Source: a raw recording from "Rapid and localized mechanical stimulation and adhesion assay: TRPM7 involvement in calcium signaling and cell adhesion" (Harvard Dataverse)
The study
The authors vibrate the soft gel beside human umbilical vein endothelial cells (HUVECs) with a glass probe and record intracellular calcium. One series varies the gel coating, and so adhesion; another compares TRPM7 siRNA with non-targeting siRNA.

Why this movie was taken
It is one of many single-field recordings collected to compare conditions, not one picked as an example. It belongs to the coating series: fully fibronectin-coated, crosslinker-activated 20 kPa polyacrylamide gel (the control), no siRNA, 37 °C. Left: DIC. Right: same field, YPet/ECFP ratio of the Cameleon calcium sensor (higher = more calcium; log colours: blue ≤1.5, cyan 2.0, green 2.7, yellow 3.7, red ≥5). Brightness follows sensor fluorescence; colour in dim areas is unreliable. Widefield, 40x; pixel about 0.4 µm (inferred). 27 uneven frames over 567 s: every 30 s to 120 s, a gap to 188 s, then every 5-11 s to 297 s, then every 30 s. The stimulus was logged within the gap (frames 5-6): probe set 6 µm from the cell edge, vibrated briefly (about 207 Hz), lifted. The vibration is not filmed and the probe position not logged. Fluorescence was smoothed, background-subtracted and channel-aligned; no bleach or drift correction.

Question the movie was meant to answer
Does the calcium ratio in the cell change after the vibration, and if so where, when and by how much?

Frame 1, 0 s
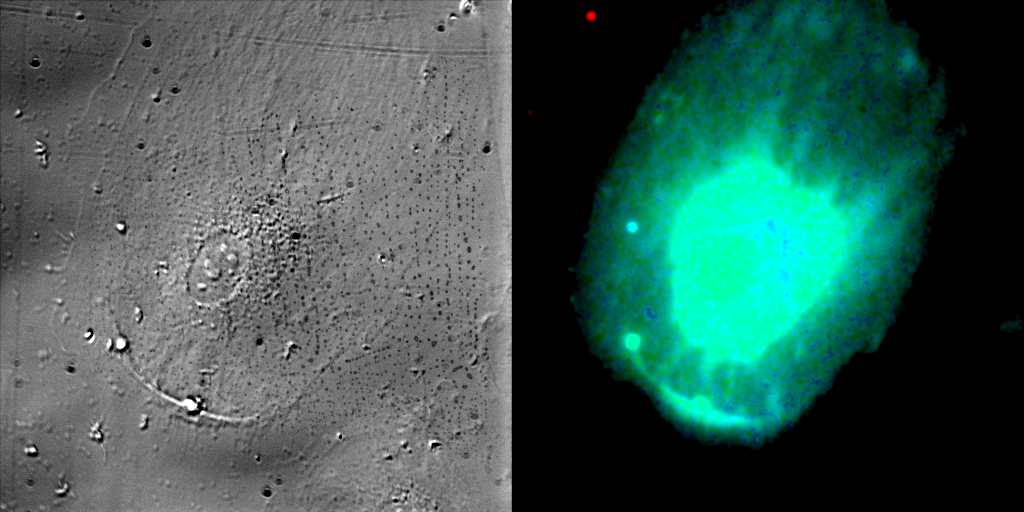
This is one sensor-bearing HUVEC, well spread on stiff, fully fibronectin-coated gel; its far lamella runs out of the field, and a granular patch below its fold side is probably part of a neighbour with no detectable sensor. DIC shows its nucleus with several nucleoli, organelle-rich granular cytoplasm beside it, and a broad, thin lamella; a raised, curved fold, probably a ruffle or retracted margin, lies near one edge. Integrins normally tie fibronectin to the contractile actin network, so gel motion should pull on the membrane and cytoskeleton.

Endothelial cells keep cytosolic calcium near 100 nM by pumping it out and into the ER. Force can raise it by opening plasma-membrane channels (TRPM7 is the study's candidate) or through IP3-driven ER release. Calcium binding folds Cameleon, increasing energy transfer from ECFP to YPet and so the ratio. The experiment asks whether a brief vibration of the gel beside the cell triggers such a rise through its adhesions.

Before the stimulus, the cell appears to be at rest: the ratio is low and nearly even, roughly 2.0-2.4, with no local hot spot. The nuclear region reads only slightly higher than the neighbouring granular cytoplasm, which may reflect sensor environment or autofluorescence rather than calcium. The cell centre and the fold shine because more sensor-filled cytoplasm is stacked there, not because calcium is high. One frame cannot exclude slow spontaneous oscillations; the coming baseline frames test that.

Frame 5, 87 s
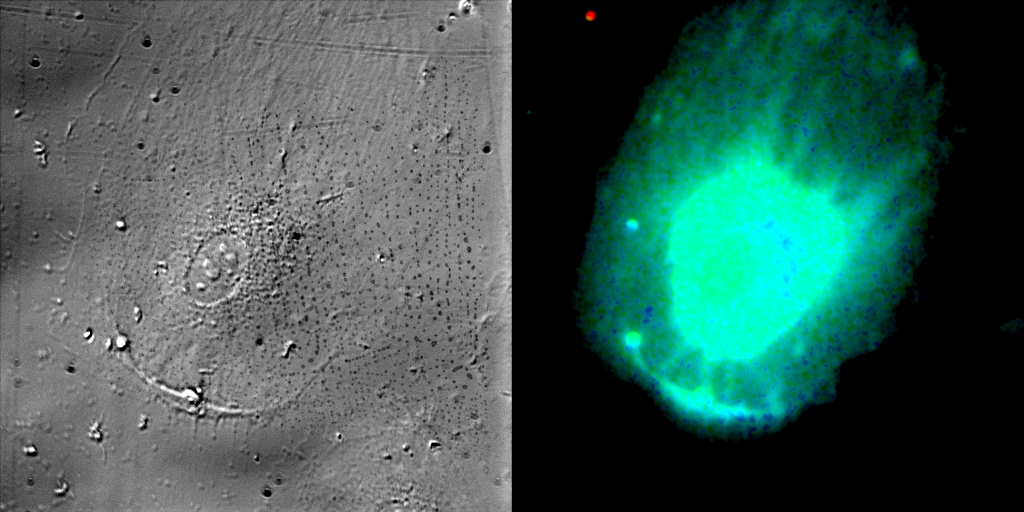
The cell keeps cytosolic calcium at rest while it slowly pulls in one margin. Over five frames the Cameleon ratio stays near 2.0-2.4, with no spike, wave or lasting hot spot, so pumps and leaks appear balanced. This argues against spontaneous oscillations lasting about a minute or longer, though a brief transient could fall between frames. By the logged schedule this frame is really at about 120 s, making it the last baseline before the vibration.

The curved fold moves a few micrometres toward the nucleus, beyond the slight field drift. Fine strands appear on its outer side, and the neighbouring thin edge withdraws. This favours a retracting margin over a ruffle: actomyosin probably pulls it in as adhesions release, leaving retraction fibres still tethered to the fibronectin. The retraction needs no global calcium rise. The new low-ratio specks along the fold are probably channel misalignment, since isolated debris shows a similar split.

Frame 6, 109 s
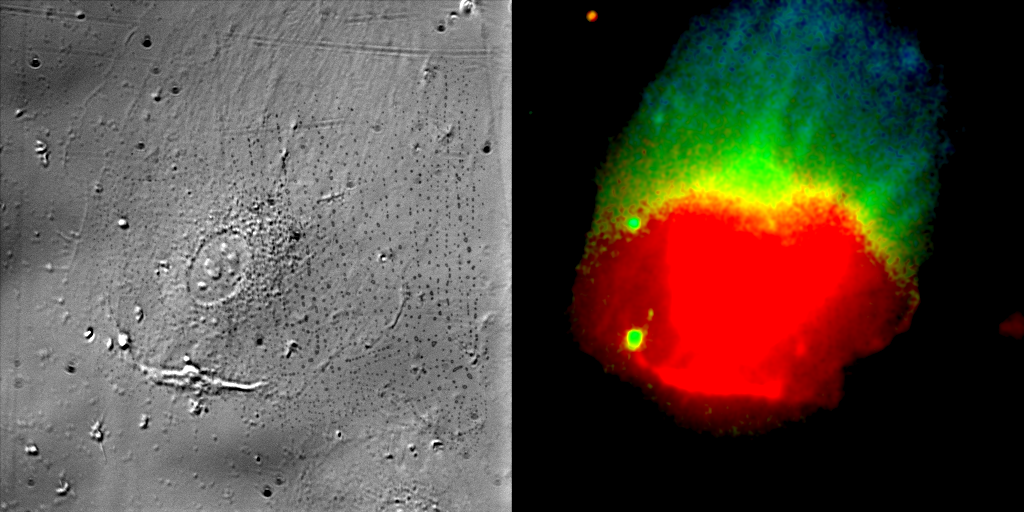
The cell now carries a large, strongly polarised calcium rise, and its fold-side margin has been pulled or pushed abruptly inward. The nuclear region and the half bearing the fold exceed a ratio of 5, the display ceiling, so the peak is unknown. Beyond the nucleus the ratio grades down to 2.7 over about 40 µm, and to no more than its resting value in the far lamella. This frame is really at 188 s, the first after the vibration, so stimulation is the likely trigger.

The one-sided gradient suggests a wave caught crossing from the fold side, perhaps where the probe acted. Its origin and travel were not seen. Local entry through stretch-sensitive channels followed by IP3-receptor release from the ER would fit, as would entry plus diffusion. The nucleus probably fills through its pores. Retained sensor argues against gross rupture, not against a small tear.

The fold jumped 10 µm or so in the 68 s gap, after only about 3 µm in the previous 120 s. It straightened, the retraction fibres outside it faded, and a clump at its outer face stayed behind on the gel. Slow retraction began at resting calcium, but this jump could be adhesion rupture, direct displacement by the gel or probe, or calcium-driven contraction; the gap hides which came first. A thin ridge, probably a ruffle, has also risen along the neighbouring lateral margin.

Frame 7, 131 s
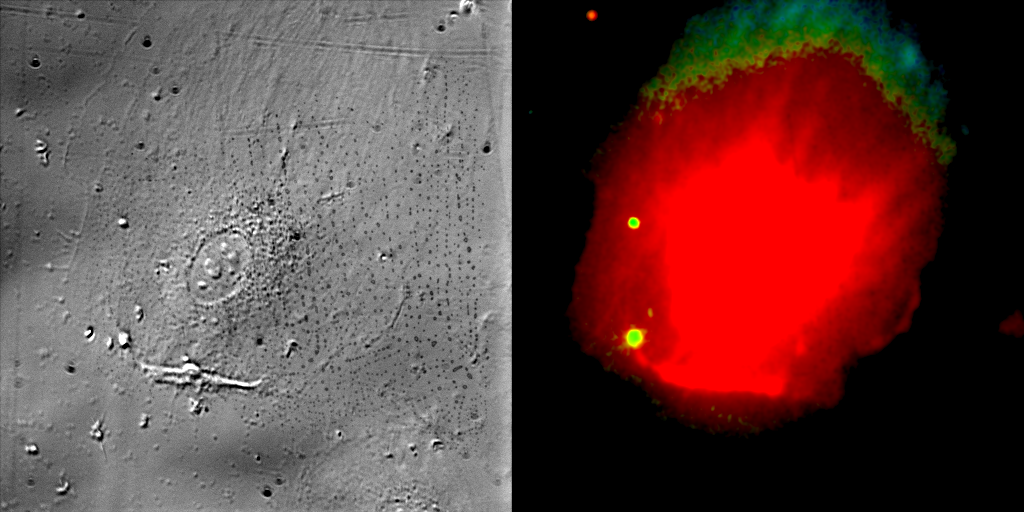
The calcium rise is travelling through the cell as a wave, moving away from the fold side. The boundary that lay just beyond the nucleus has advanced across most of the visible far lamella, roughly 45-65 µm. By the logged schedule 5 s passed, so the front moves at about 9-13 µm/s. Lamella that read 2.0-2.7 now exceeds 5; only a far strip remains lower. The lamella looks dim because it is thin, not because calcium is lower there.

The front has steepened: the fall from the ceiling to 2.7 now takes about 15 µm, where it took nearly 40. Diffusion alone would flatten a front, so this favours relayed release, with each stretch of ER probably discharging through IP3 receptors as calcium and IP3 reach it. In similarly vibrated HUVECs, EGTA abolished most responses, while emptying the ER or blocking phospholipase C left mostly local ones (PMC3203865), as expected if entry starts the signal and the ER spreads it. Entry plus buffered diffusion is not excluded here because the peak is clipped. What opened the first calcium source remains unseen.

Behind the front the ratio is still above 5, so any recovery is hidden by saturation. The fold settles inward by only about 1 µm, so the jump seen after the gap is not continuing at that rate while calcium is high.

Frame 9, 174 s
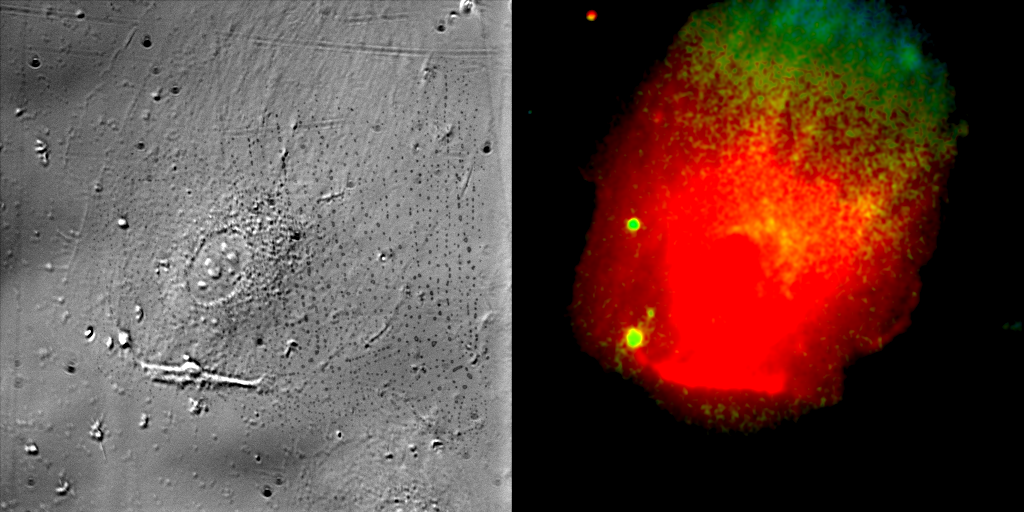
The cell has started clearing the calcium while its fold side stays loaded. The wave first pushed only 7-10 µm farther into the far lamella in 6 s, at 1-2 µm/s against about 10 before, and the last strip in view rose only partly. Then, by the logged schedule within about 7 s, the ratio fell across the far lamella to roughly 2.5-4.5, lowest farthest from the fold. This is broad local recovery rather than a front running backward.

The nucleus still exceeds 5, while the granular cytoplasm beside it has dropped to about 4.4-4.5, below the lamella just beyond it. SERCA pumps on its ER probably clear that cytoplasm; the nucleoplasm must drain through pores, although sensor environment could contribute.

The region reached last recovers first, so the cell is not giving one identical pulse everywhere. The fold side may have peaked higher or still have calcium entering, while the thin lamella may clear faster through plasma-membrane pumps. The slowing front fits a relay failing where ER is sparse, or a diffusing pulse running out. The outline and fold remain nearly unchanged.

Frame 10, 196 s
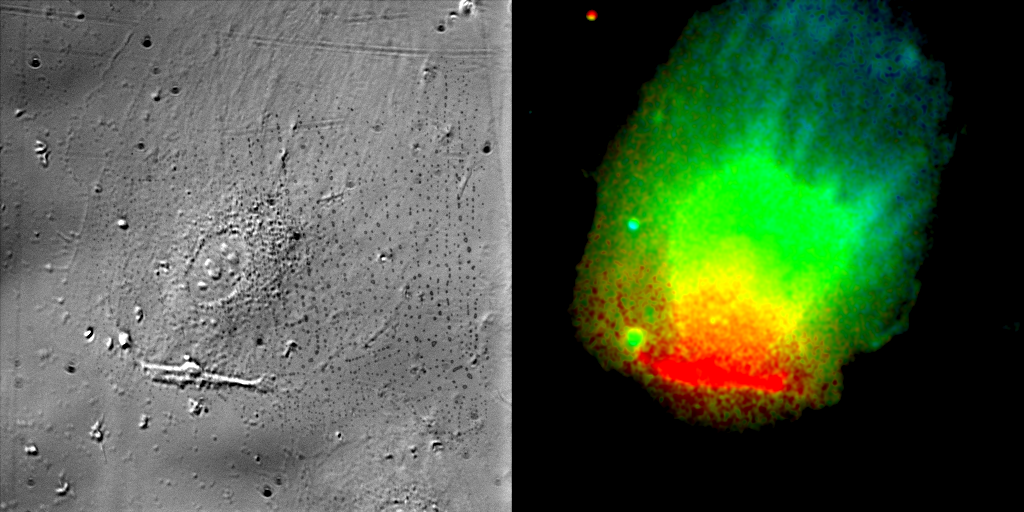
The cell is now clearing calcium almost everywhere, while the fold side remains a high-calcium pole. Within one real interval of 10 s, the far lamella has returned to roughly its resting ratio, near 2.1-2.4. The granular cytoplasm has fallen to about 2.5-2.8, and the nucleus from above 5 to roughly 3-3.7. Calcium then climbs toward the fold, which still exceeds 5. SERCA and plasma-membrane pumps probably drive this fall, helped by closing release channels.

The nucleus reads only slightly above its surroundings, so it drains nearly as fast as the cytoplasm and is not a lasting store. The thin margin outside the fold still reads high, though noisily, so my idea that thin lamella simply clears faster cannot explain the whole gradient. A lingering source on the fold side, such as calcium entry or a minor membrane leak, fits better; a higher clipped peak there remains possible.

The fold has moved only 1-2 µm since the first post-stimulus frame, so the sustained calcium there is not driving further rapid retraction.

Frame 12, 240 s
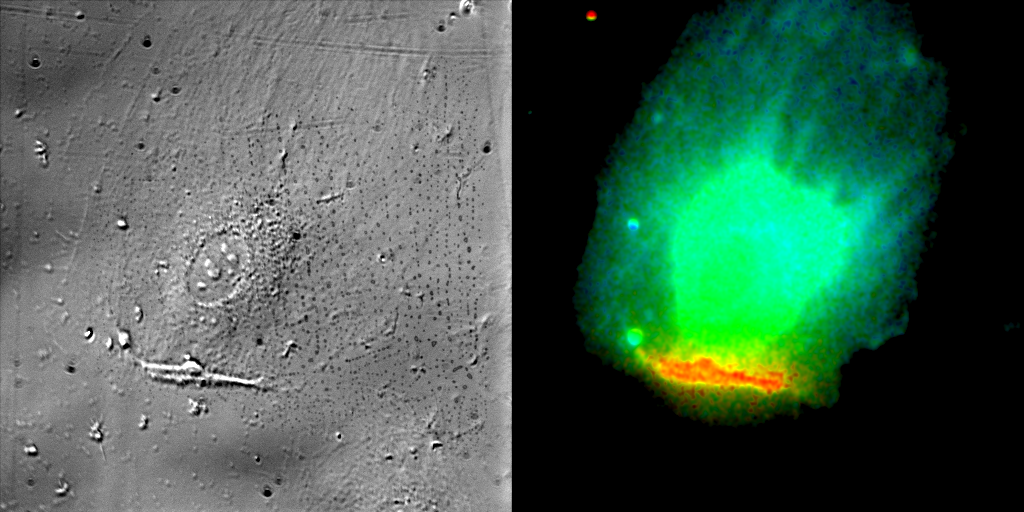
The cell is finishing recovery, and the high-calcium pole on its fold side is now shrinking and weakening. Over two real intervals, about 10-22 s by the logged schedule, the nucleus falls from roughly 3-3.7 to 2.5, and the granular cytoplasm to about 2.2, close to rest. Most of that fall comes in the first interval, as expected if pumps slow when calcium nears its set point. The far lamella stays near 2.

The fold drops below the display ceiling to about 4-4.7, so its decline can now be followed. Calcium still falls steeply within some 10-15 µm toward the nucleus. Such a gradient should flatten by diffusion, so a waning source there, perhaps closing channels or a resealing leak, probably still feeds it against the pumps. Slow clearance in the fold could contribute, but the thin margin outside also remains raised. The fold read near rest before stimulation, so thickness alone does not explain its ratio. No clear contraction follows.

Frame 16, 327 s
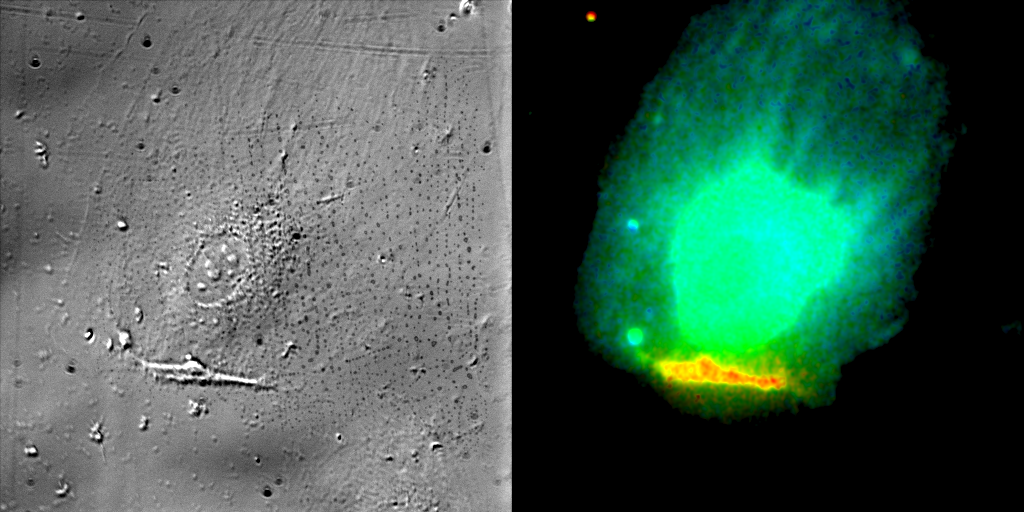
The cell has nearly restored resting calcium in its body, while its fold-side pole declines slowly. Over four real intervals, 40 s, the nucleus eases from about 2.4 to 2.3 and the granular cytoplasm to near 2.1, both within the baseline range. The far lamella holds near 2.2, with no second wave.

The fold falls only from roughly 4.3-4.5 to about 3.9-4.1, in small steady steps, by similar amounts at its two ends. The raised zone between fold and nucleus drops towards 2.5 and narrows. Pumps therefore seem to be confining the calcium as its supply wanes. Such slow decay beside recovered cytoplasm strengthens the case for weak continuing input, probably through plasma-membrane channels. A leak is harder to sustain, since laser-wounded HUVECs reseal within about 30 s (PMC10161044), though a different wound could last longer. Poor local pumping, or a sensor change within the fold, could contribute.

The fold hardly advances, so sustained local calcium has not visibly accelerated retraction. The thin lateral ridge that rose with the main calcium rise flattens away as the body returns to rest, as a transient ruffle would.

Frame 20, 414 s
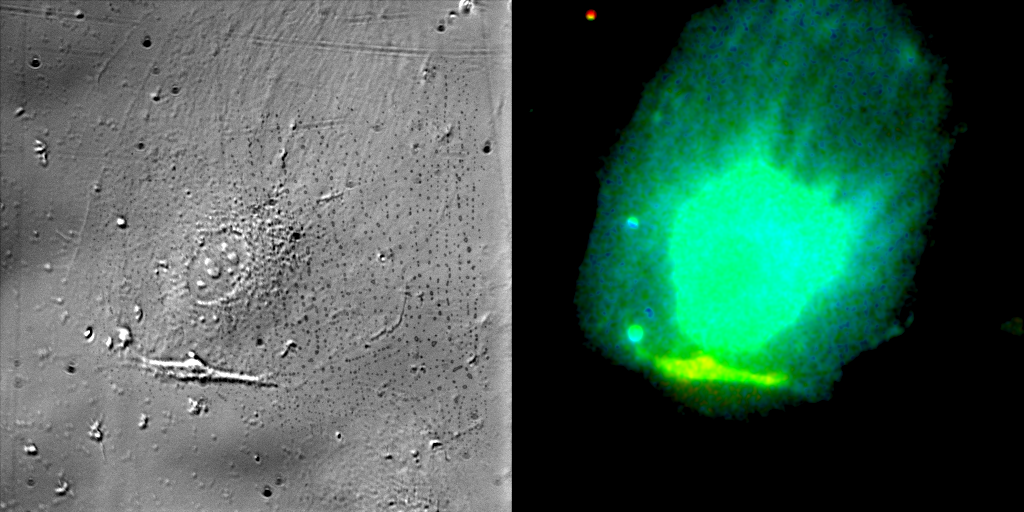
The cell briefly recharges one part of its fold-side pole, then lets it run down. The fold stays near 3.9-4.3 at first and climbs to about 4.6 in its broad end, while the tapered end does not rise. It then drops to roughly 3.1-3.4 along its whole length. By the logged schedule the rise and fall each fit within one 30 s interval. The nucleus (about 2.3) and most of the lamella (about 2.2) hardly respond, so pumps and buffers confine the flare and it triggers no second wave. A patch of far lamella some 20 µm across reads faintly higher in the flare frame, perhaps a separate small local release.

This corrects the steady decline I described: the supply fluctuates. Intermittent channel opening or local ER release fits better than smooth membrane resealing, though a leak could reopen. The final drop suggests the source is closing, and the lamella beyond the tapered end falls toward rest, near 2.5.

The fold hardly moves. The thin ridge along the neighbouring lateral margin returns, faintly with the flare and strongly 30 s later, where it had flattened away after the main rise; this is probably renewed ruffling. Its own calcium is near rest, so a link to the flare is unproven.

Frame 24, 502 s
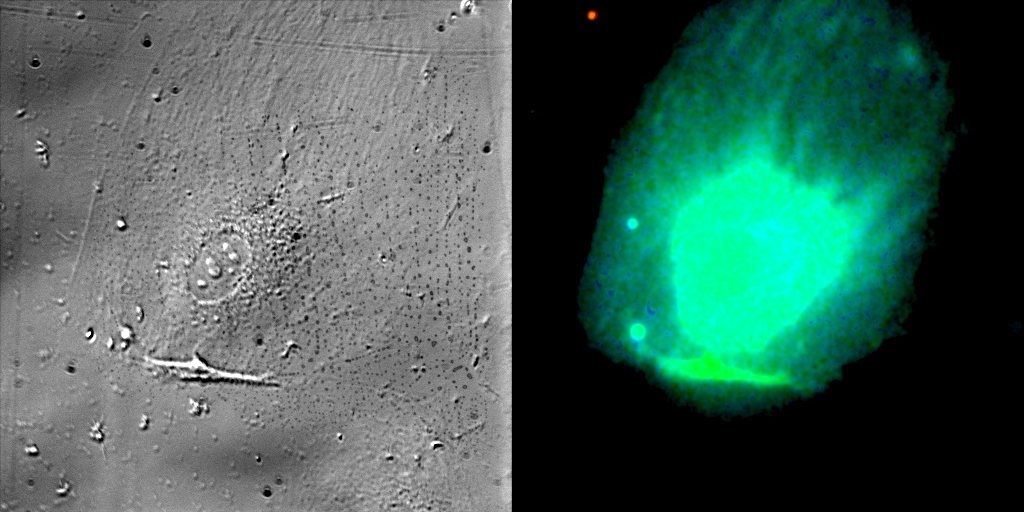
The cell has largely shut off its fold-side calcium supply, and pumps have brought the pole close to rest. In the first interval, 30 s by the logged schedule, the fold falls from about 3.1-3.4 to 2.6-2.75. It then eases for another 60 s or so and levels at about 2.4-2.6, still slightly above its pre-stimulus 2.2-2.3. The thin margin outside it also settles, to roughly 2.2, while the nucleus (about 2.3) and far lamella (about 2.2) hold steady, with no further flare or wave.

A quick drop followed by a slow approach to a plateau suggests that the main source closed, leaving perhaps a weak leak or a few open channels balanced by pumping. Retraction packing the fold could also have altered the sensor's surroundings.

The fold's broad end draws inward only slightly. The lateral ridge flattens away a second time, which favours repeated transient ruffling over early retraction.

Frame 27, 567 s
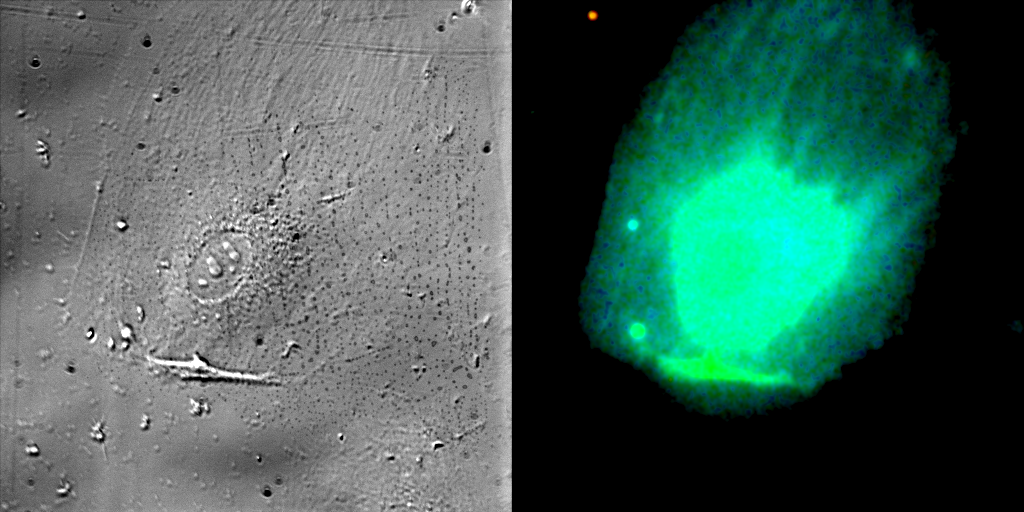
The cell stays in its recovered state through the end of the recording, with no new flare or wave over the last 90 s. The nucleus holds near 2.3, the granular cytoplasm near 2.1 and the far lamella near 2.2, so pumps and leaks again balance at about the pre-stimulus level.

The fold keeps a small excess, about 2.4-2.6 against 2.2-2.3 before the stimulus, with only frame-to-frame flicker. Calcium would diffuse out of so narrow a region within seconds, so a true excess needs steady input. A plateau now lasting about 2 min makes altered sensor surroundings or optical path in the compacted fold at least as likely as the weak leak I suggested. The fold itself barely moves.

Overall, calcium rose past a ratio of 5 from the fold side outward, left the cell body within about a minute of the first post-stimulus frame, and lingered about 3 min in the fold. The timing implicates the vibration, but the movie does not identify the channel.

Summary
This spread HUVEC holds cytosolic calcium low by pumping it out and into the ER, and after stimulation it lets in or releases a large pulse, then clears it. Times follow the logged schedule. From 0 to 120 s, Cameleon stayed near 2.0-2.4 while the fold-side margin retracted about 3 µm. By 188 s, the first post-stimulus frame, that margin had jumped inward a further 10 µm or so, leaving residue on the gel; the fold side and nucleus exceeded 5 but the far lamella was at rest. In the next 5 s the front crossed most of the visible lamella, steepening, at about 9-13 µm/s, then slowed to 1-2 µm/s. The far lamella recovered by about 216 s and the nucleus nearly so by 236 s, probably through SERCA and plasma-membrane pumps. The fold remained a calcium pole, flared at one end around 327 s without starting another wave, fell to 2.6-2.75 by 387 s, and stayed slightly raised to 567 s. Entry relayed by IP3-driven ER release best fits the steepening front and drug tests in similarly vibrated HUVECs (PMC3203865); entry plus diffusion is not excluded.

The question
Partly answered. Calcium clearly rises after the logged vibration, from a steady baseline (frames labelled 0-87 s). The frames labelled 109 and 131 s show it spreading from the fold side across nearly all of the cell in view, from about 2.0-2.4 to above 5. That is at least a doubling of ratio; clipping hides the peak, and ratio is not concentration. Frames labelled 174-240 s show the far lamella recovering first and the fold last; 414-567 s show the late decline. Onset and origin fall in the unfilmed 120-188 s gap. Without a sham stimulus, vibration is the likely trigger but unproven: another fully coated cell (2011-04-30, D1-C3) showed a local rise before its own stimulus. The channel is not identified.

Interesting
1. The fold held high calcium for about 3 min and flared at its broad end while the body rested. Intermittent channel opening may feed it; a leak is possible, though laser-wounded HUVECs reseal within about 30 s (PMC10161044) (moderately confident in the pole, less in its cause). Remove external calcium, add a membrane-impermeant dye, and image a calcium-insensitive ratio control.

2. The front steepened as it crossed the lamella but then slowed sharply, and the last strip in view rose only partly. Relay may fail where ER is sparse, or a diffusing pulse may be running out (low confidence; few frames, clipped peak). Image faster with a lower-affinity sensor and an ER marker, and block IP3 receptors or deplete the ER.

3. The fold-side margin crept inward at resting calcium, jumped in the stimulus gap, then nearly stopped while fold calcium was still high; a lateral ruffle appeared after the gap and again around the flare. The vibration may have broken adhesions and let tension recoil the margin, or probe contact or calcium-driven contraction may have moved it (confident in the jump; its cause and order relative to calcium are unseen). Film the margin through the stimulus, with sham probe placement, calcium chelation and myosin inhibition.

